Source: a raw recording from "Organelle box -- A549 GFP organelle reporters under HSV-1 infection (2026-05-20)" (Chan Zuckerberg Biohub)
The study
Live A549 human lung adenocarcinoma cells, each well carrying one GFP-tagged organelle marker, are left uninfected or infected with mCherry-tagged herpes simplex virus 1 at MOI 3 and imaged on a spinning-disk confocal every 3 h. The collection pairs organelle reporters with label-free phase, a nuclear stain and the virus signal.

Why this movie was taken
It is one of 9 uninfected control fields (well A2) for the GOLGA2 marker, for comparison with 16 infected fields (well B2). Four panels show one field: top left, GFP-GOLGA2 (Golgi apparatus), maximum projection that may not span the cells' whole depth; top right, phase reconstructed from brightfield, one plane; bottom left, the virus's mCherry channel, one plane; bottom right, Hoechst (DNA), one plane. 0.349 µm per pixel. There are 8 frames, at 0 to 21 h after virus was added to the infected wells; none was added here. Cells can move, divide or detach unseen between frames. Fluorescence is reduced in size, gamma 0.7, fixed contrast; bright parts can saturate. Bleaching, drift and focus are uncorrected. Fields of one well may overlap and are not independent replicates. Nobody chose this field for what it shows.

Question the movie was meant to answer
Without virus, do the Golgi marker, cell number and shape, nuclei and mCherry channel change over 21 h, and if so how?

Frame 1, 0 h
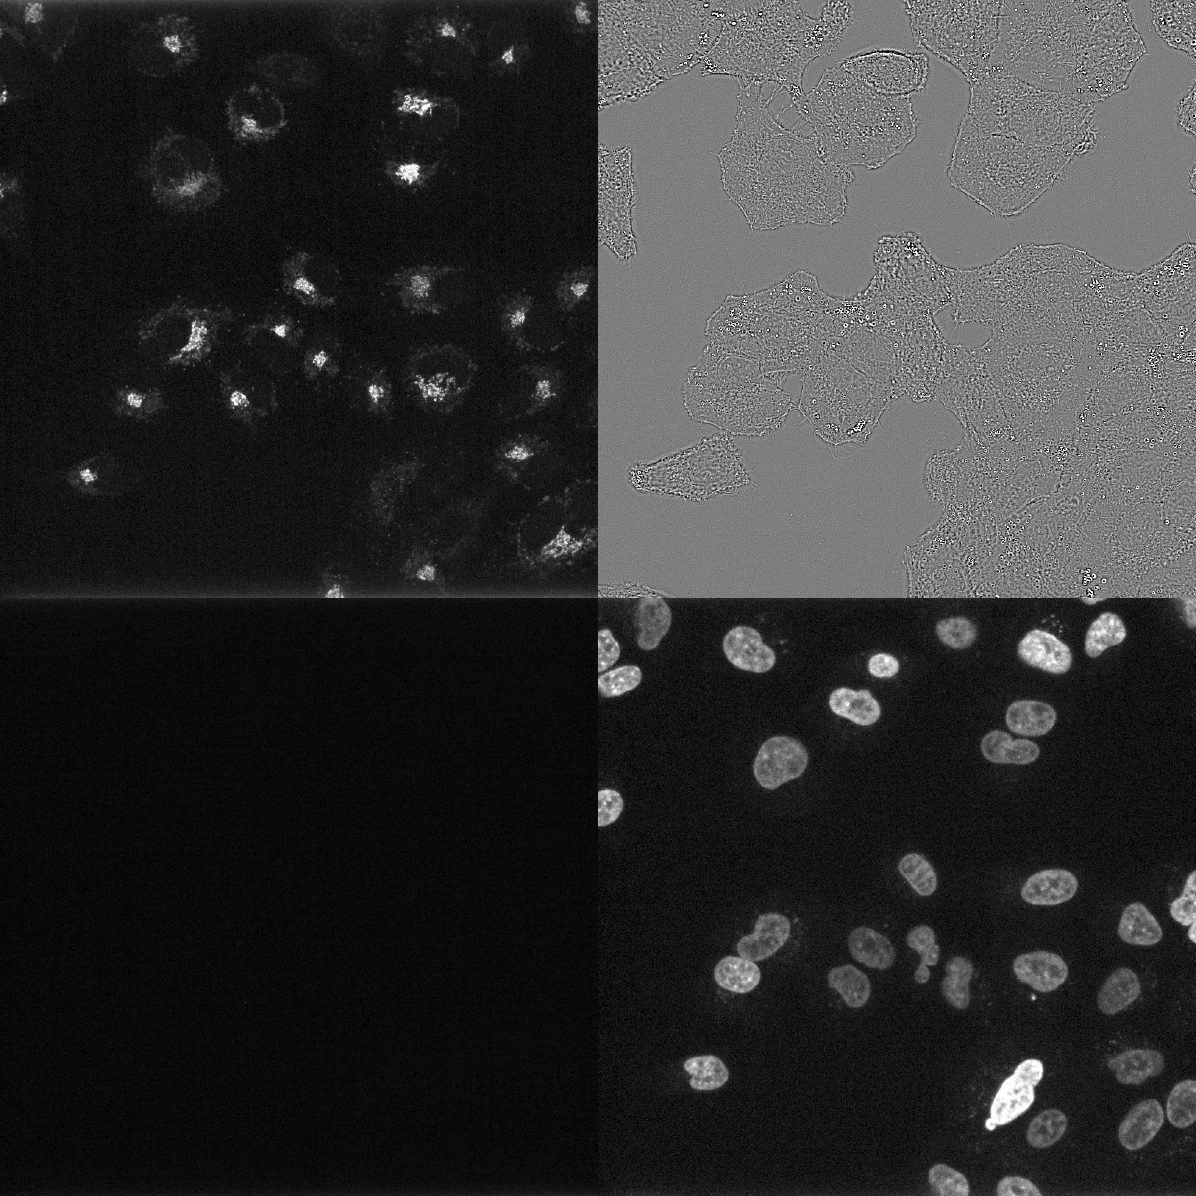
These A549 cells are lung adenocarcinoma epithelium, and each keeps its Golgi as a ribbon of stacked cisternae near the nucleus. GOLGA2 (GM130) is a cis-Golgi matrix protein that helps tether incoming vesicles and link the stacks, while dynein gathers the membranes along microtubules toward the centrosome. In other work, the ribbon breaks up and reforms at each mitosis, and HSV-1 disperses it as virions use the secretory pathway. This uninfected field tests how much the Golgi, nuclei and cell number change through growth, migration and imaging alone.

At the start, the cells are in interphase, with no condensed mitotic chromosomes evident. They spread flat in cohesive islands separated by bare substrate, leaving room to migrate and divide. Most labelled cells hold GOLGA2 in one compact juxtanuclear cluster, but a few larger cells have looser ribbons with puncta around the nucleus, and a few show only faint, diffuse signal. Scattered Golgi therefore exists here without virus. The mCherry channel is dark, as expected.

Nuclei are already heterogeneous: several are indented or lobed, and one is very bright, elongated and budded, perhaps polyploid or dying. A small nucleus lies in an oval body over or inside a neighbouring cell, possibly cell engulfment, though simple overlap could look the same.

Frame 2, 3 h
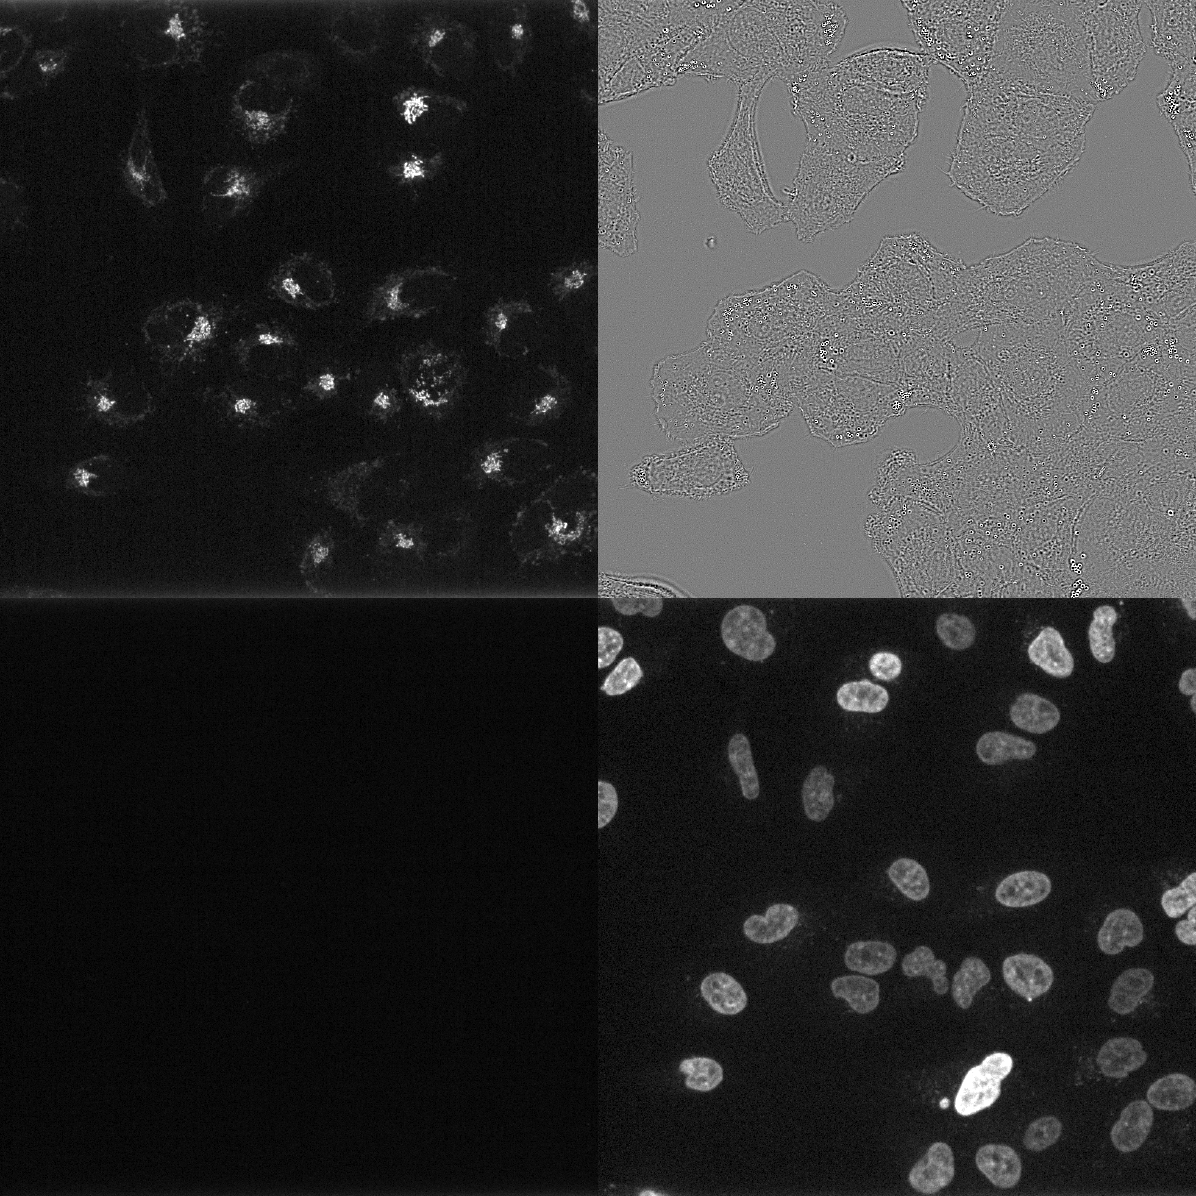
One cell has probably completed mitosis. The large, round nucleus in the upper-left island has been replaced by two smaller nuclei in separate cells, and its loose GOLGA2 ribbon by two Golgi, one compact and one stretched along a narrow, curved daughter. Division itself fell between frames, but the daughters have already respread and rebuilt juxtanuclear Golgi, so mitotic fragmentation was transient.

In the central island, a larger cell's ribbon, gathered on one side of the nucleus at 0 h, has spread into puncta across the face of its intact, uncondensed nucleus. Ribbon unlinking can precede mitosis in G2, and in RPE1 cells the Golgi already leaves the centrosome and spreads along the nuclear envelope from S phase (PMC7290758), but this could also be ordinary remodelling. Most other Golgi remain compact.

Cells advance into bare substrate and narrow gaps between neighbours, probably by lamellipodial crawling. The very bright nucleus now has a separate DNA body beside it, probably the small bud that capped one end at 0 h, since the large lobe at its other end remains. The small-nucleus cell looks flatter, favouring overlap over engulfment. mCherry remains dark.

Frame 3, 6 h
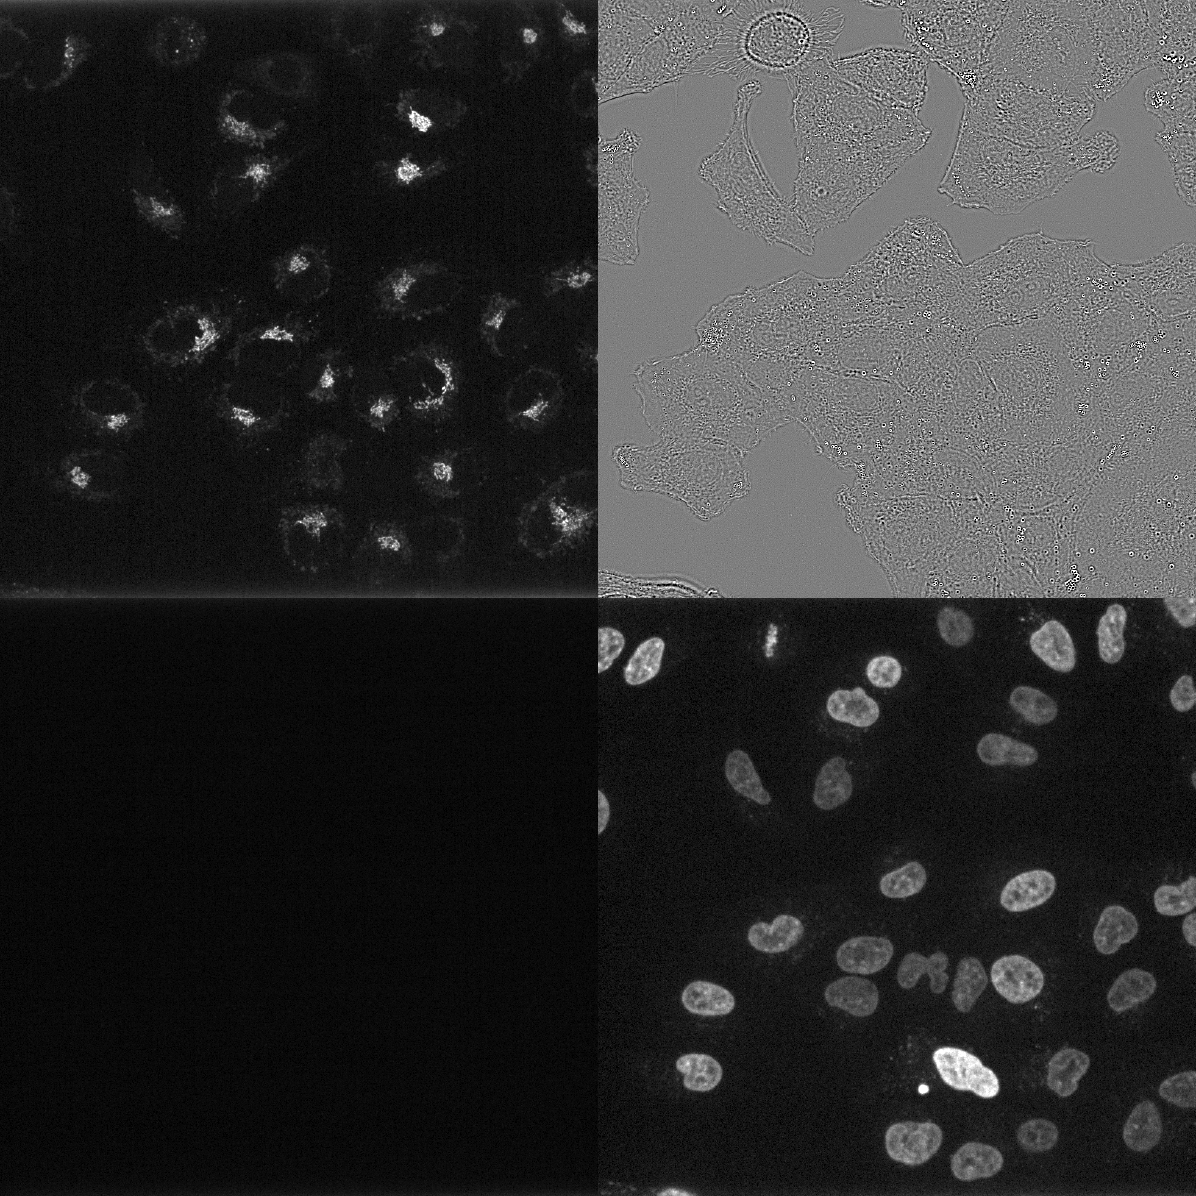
The flat cell at the top of the upper-left island has entered mitosis. Its large notched nucleus has condensed into a narrow chromosome plate seen edge-on, consistent with metaphase, and the cell has rounded up, leaving retraction fibres anchored to the substrate. Its compact GOLGA2 cluster is now a diffuse haze with a few puncta. In other work, CDK1 phosphorylates GM130, which favours importin-α binding and so keeps the tether p115 off, helping the Golgi vesiculate for partitioning (PMC6754406).

The scattered Golgi in the central island has instead regathered into an arc around an intact, rounder nucleus. Mitosis is not under way there, but the arc fits either reversible remodelling or the spread along the nuclear envelope that RPE1 cells show in S and G2 (PMC7290758). The narrow daughter's stretched Golgi has also become more compact.

The lower-left cell, which met the central island only at a corner before, now joins it along a broad edge as cells keep spreading. The very bright nucleus keeps its large lobe, and the compact DNA body stays separate nearby, consistent with material pinched off as a micronucleus. mCherry remains dark.

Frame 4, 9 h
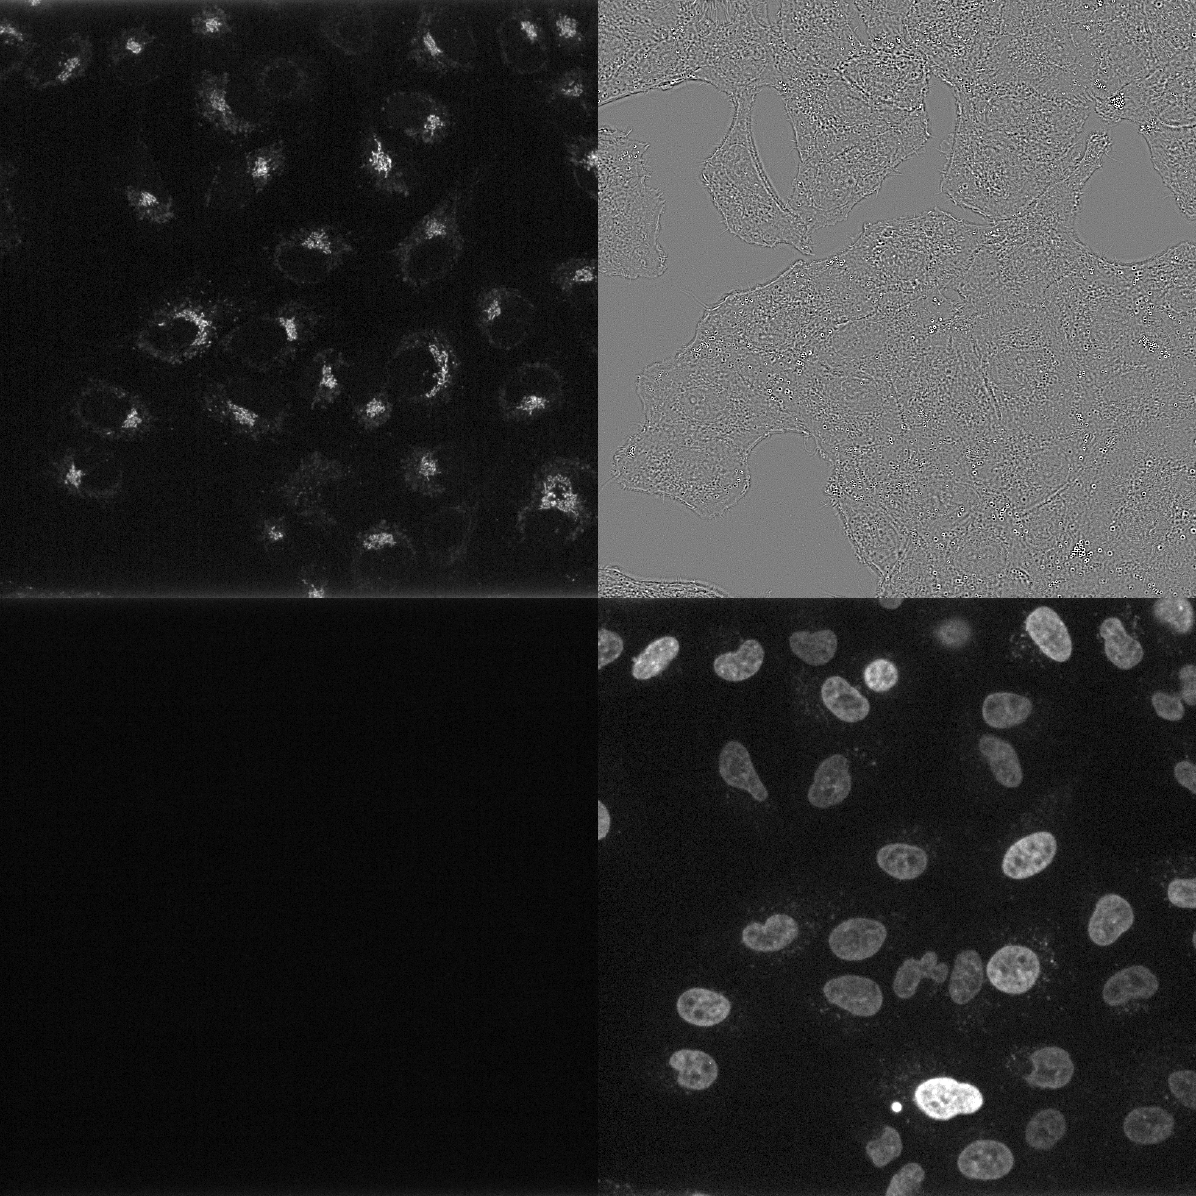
The mitotic cell in the upper-left island has divided. Two separate interphase nuclei replace its metaphase plate, each with a compact juxtanuclear GOLGA2 cluster, and the rounded body has flattened. The disperse-and-regather cycle is therefore bracketed within one lineage: in other work, CDK1 inactivation restores tethering and dynein recollects the membranes. A second cell, at the lower edge of the central island, probably divided entirely between frames, as its notched nucleus and broad ribbon have become two smaller nuclei with small Golgi.

A cell at the top of the central island now reaches across the gap toward the upper-right island. Its Golgi has moved to the protruding side of its nucleus, consistent with front-directed polarity, though cause and effect are unresolved.

The central arc-shaped Golgi persists around an uncondensed nucleus, so S or G2 phase remains as possible as ordinary remodelling. At the top of the field, a cell with only faint, diffuse GOLGA2 now has a blurred nucleus, probably lifted above the imaging plane. The compact DNA body has moved with the very bright nucleus, so it probably shares that cell, perhaps as a micronucleus. Faint extranuclear Hoechst puncta are more evident, possibly lysosomal dye. mCherry remains dark.

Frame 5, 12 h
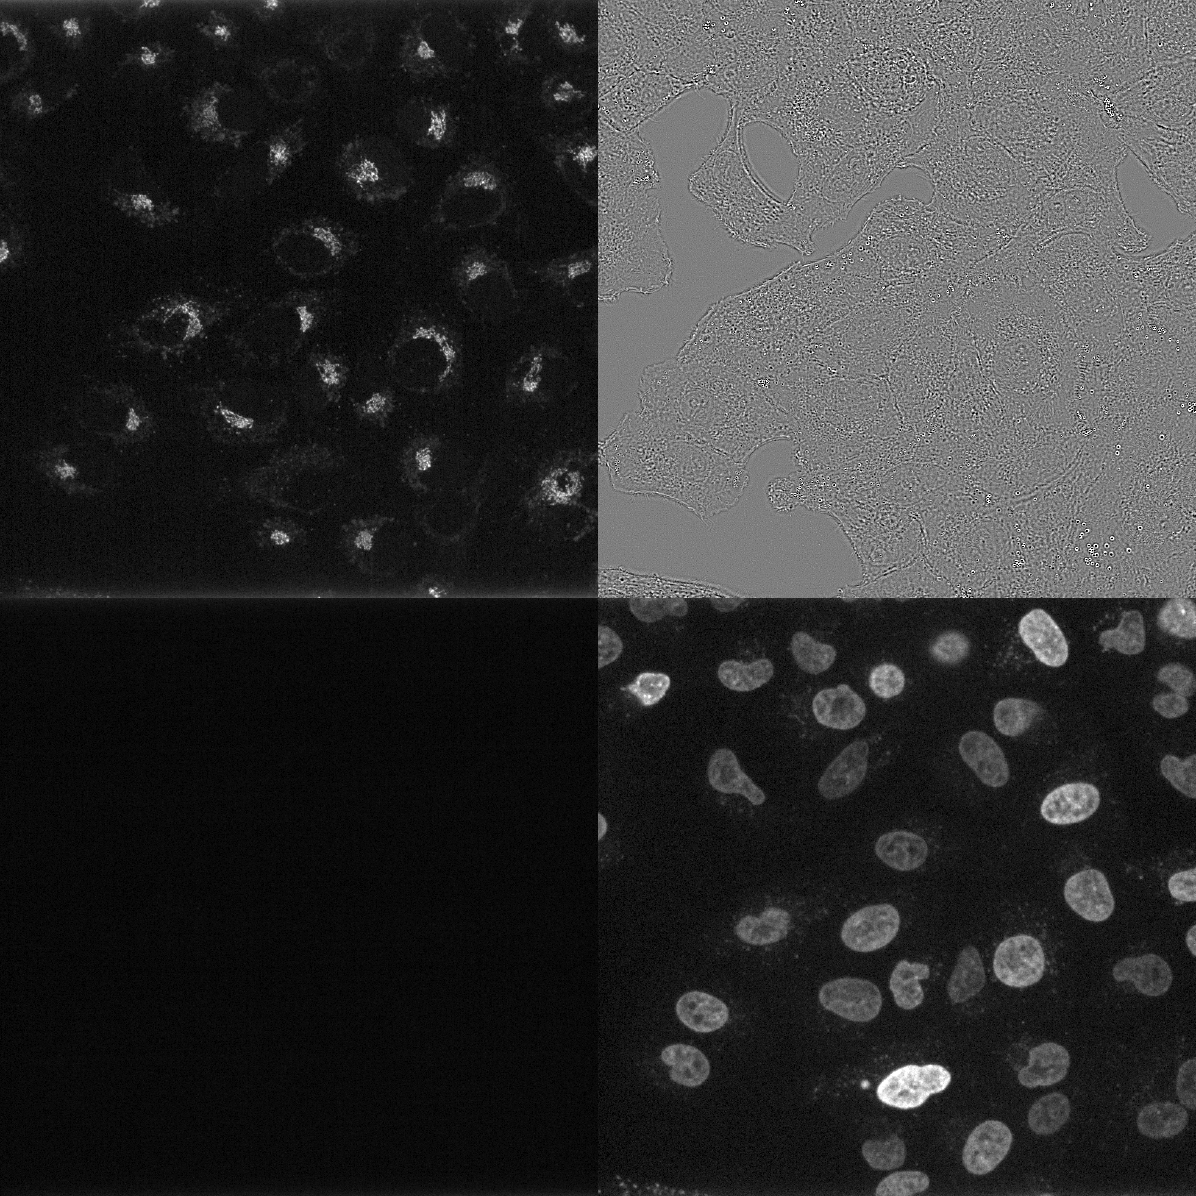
The cells have spent this interval migrating and joining into a more continuous sheet, with no clear new division. The bridging cell has drawn its nucleus toward the upper-right island, its Golgi still on the leading side, and the two gaps it lay between have shrunk to a pocket and a slit. Its polarity therefore persisted through the advance. Adhesion between meeting edges probably consolidates these contacts.

Near the upper-left border, one oval nucleus has become small, angular and brighter, with dense Hoechst foci. Compression, early apoptosis or early mitotic condensation could explain this; its Golgi still seems compact, and no fragmentation is visible. The central multilobed nucleus has remodelled into a C shape, showing how deformable interphase nuclei are.

The cell with the very bright nucleus retains only dim, scattered GOLGA2 as both shift together, so this abnormal Golgi has persisted without virus. The divided cells' Golgi remain compact, the central arc persists, and mCherry stays dark.

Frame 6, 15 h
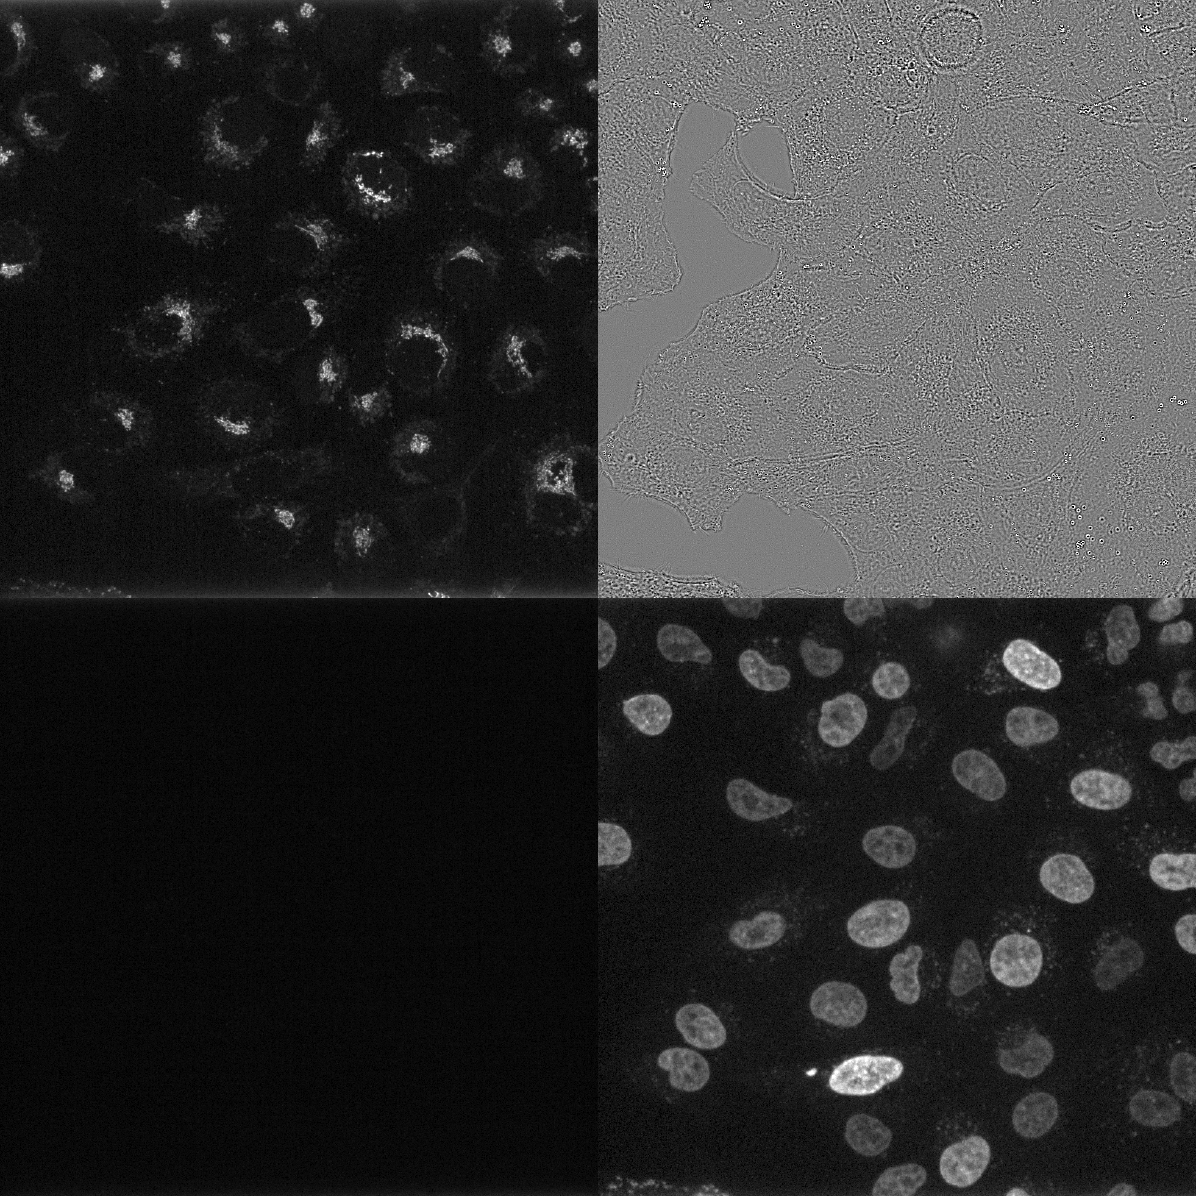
The upper-right island now holds a cell whose Golgi has reorganised sharply: its compact GOLGA2 cluster has opened into a broken ring of bright clumps around the nucleus. The DNA is still uncondensed. In RPE1 cells the Golgi extends along the nuclear envelope through S phase and largely encircles the nucleus in G2 (PMC7290758), so this cell may be nearing division, though reversible remodelling is possible.

At the top-right corner, a large bright nucleus has probably divided, as two smaller nuclei with separate Golgi now occupy its place; the field edge hides part of this. At the top of the sheet, a cell with only faint, diffuse GOLGA2 has rounded up. Its nucleus, blurred since 9 h, is now barely detectable, probably because its DNA lies above the imaging plane. Mitosis, detachment or death all remain possible.

The angular nucleus near the upper-left border has relaxed into a larger, dimmer oval beside a compact Golgi, which favours transient compression over apoptosis or mitotic condensation.

Crawling cells have closed the pocket and the right-hand gap. The very bright nucleus has become a smoother oval and moved with its DNA body as its cell stretches, and GOLGA2 there stays dim and scattered. mCherry remains dark.

